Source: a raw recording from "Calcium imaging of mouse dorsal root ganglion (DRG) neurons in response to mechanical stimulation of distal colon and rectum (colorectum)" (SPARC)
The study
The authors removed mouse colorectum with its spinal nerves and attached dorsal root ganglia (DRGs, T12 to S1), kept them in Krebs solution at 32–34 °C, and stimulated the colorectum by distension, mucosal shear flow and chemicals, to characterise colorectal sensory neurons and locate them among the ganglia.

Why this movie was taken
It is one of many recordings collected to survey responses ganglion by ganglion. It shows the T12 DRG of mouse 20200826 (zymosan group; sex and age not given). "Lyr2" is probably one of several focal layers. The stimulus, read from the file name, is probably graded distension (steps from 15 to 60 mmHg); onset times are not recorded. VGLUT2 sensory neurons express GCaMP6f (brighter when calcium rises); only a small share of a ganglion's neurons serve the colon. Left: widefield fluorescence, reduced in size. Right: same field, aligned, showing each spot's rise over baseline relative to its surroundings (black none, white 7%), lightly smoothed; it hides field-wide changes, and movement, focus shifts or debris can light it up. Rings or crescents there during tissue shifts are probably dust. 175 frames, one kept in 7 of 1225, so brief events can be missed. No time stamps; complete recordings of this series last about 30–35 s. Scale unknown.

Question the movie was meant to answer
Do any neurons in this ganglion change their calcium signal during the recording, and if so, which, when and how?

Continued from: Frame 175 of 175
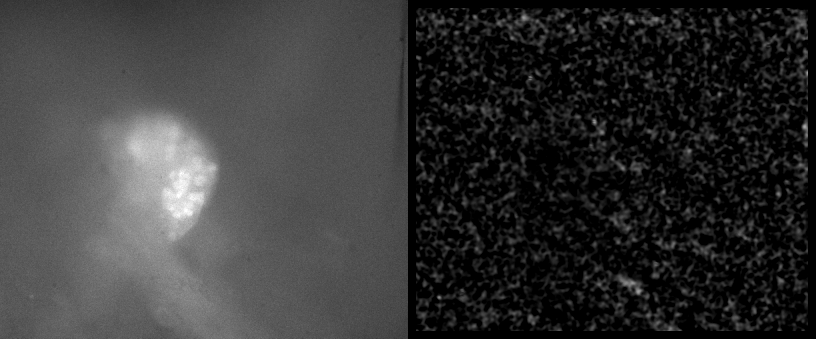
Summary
The T12 ganglion houses sensory neurons whose spikes, if they invade the soma, admit calcium and brighten GCaMP6f. Throughout the recording, the sharply focused somata showed no convincing rise; they dimmed slowly by about 4%, like the background, probably from bleaching. Times here assume about 0.2 s per kept frame.

The tissue, however, moved in an orderly way. From one resting position the ganglion was shifted four times in the same direction and released, at frames 8–31, 41–64, 73–97 and 105–130. Each hold lasted about 24 kept frames (4–5 s), with rests of about 1.5 s between. The shifts grew from about 0.4 to 0.6, 0.8 and 1.1 soma widths. After the last, the ganglion crept home by about frame 141 and stayed there. Four equal holds of rising size match the published series of 15, 30, 45 and 60 mmHg for 5 s each (PMC6513768), so distension very likely moved the tissue, though no pressure trace confirms it. The diffuse signals on the nerve border, beside the lower ganglion and off the ganglion follow its position, not calcium.

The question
No neuron resolved in this layer showed a convincing calcium response. The movie argues well against large or sustained distension responses in the sharply focused somata: none rises in any of the four probable steps, at release, or in the 7 s afterwards (141–175). A 5% brightening lasting two kept frames would have stood out while the tissue was steady. Two weak candidates both follow position. A patch over the hazy somata grew with each hold (about 0.8, 1.0, 1.4 and 1.8%), but its opposite edge dimmed and a small shift of those cells explains most of it. The protruding edge soma lit up in the rests, most clearly at 160–170, without a sharp onset. Smaller or briefer transients, responses confined to the moments of movement, and out-of-focus neurons remain untested. Silence here does not show that these neurons cannot serve the colon.

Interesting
1. The ganglion's own movement records the stimulus timing that the file lacks. Other recordings from two further layers of this ganglion show the same four rising shifts within about a frame or two, which points to a switched stimulus rather than contractions, flow or handling. Confidence is high for the timing, moderate to high for distension as cause. A pressure trace saved with the images would settle it.

2. The hazy patch, graded with the shift, could hide a pressure-encoding neuron beneath the displacement. Confidence in this is low. Refocusing on those cells, with all 1225 frames and a calcium-insensitive label to remove movement, would test it.

3. Even the probable noxious steps recruited no resolved neuron, and none fired visibly at rest, although this mouse belongs to the zymosan group. The likeliest reason is anatomy: T12 holds only scattered distal-colon neurons in mice, most lying in L6 (PMC11263295). Confidence is moderate. Repeating the series across layers and in L6 of the same mouse, with retrogradely labelled colonic neurons and saline controls, would separate absent innervation from absent sensitisation.

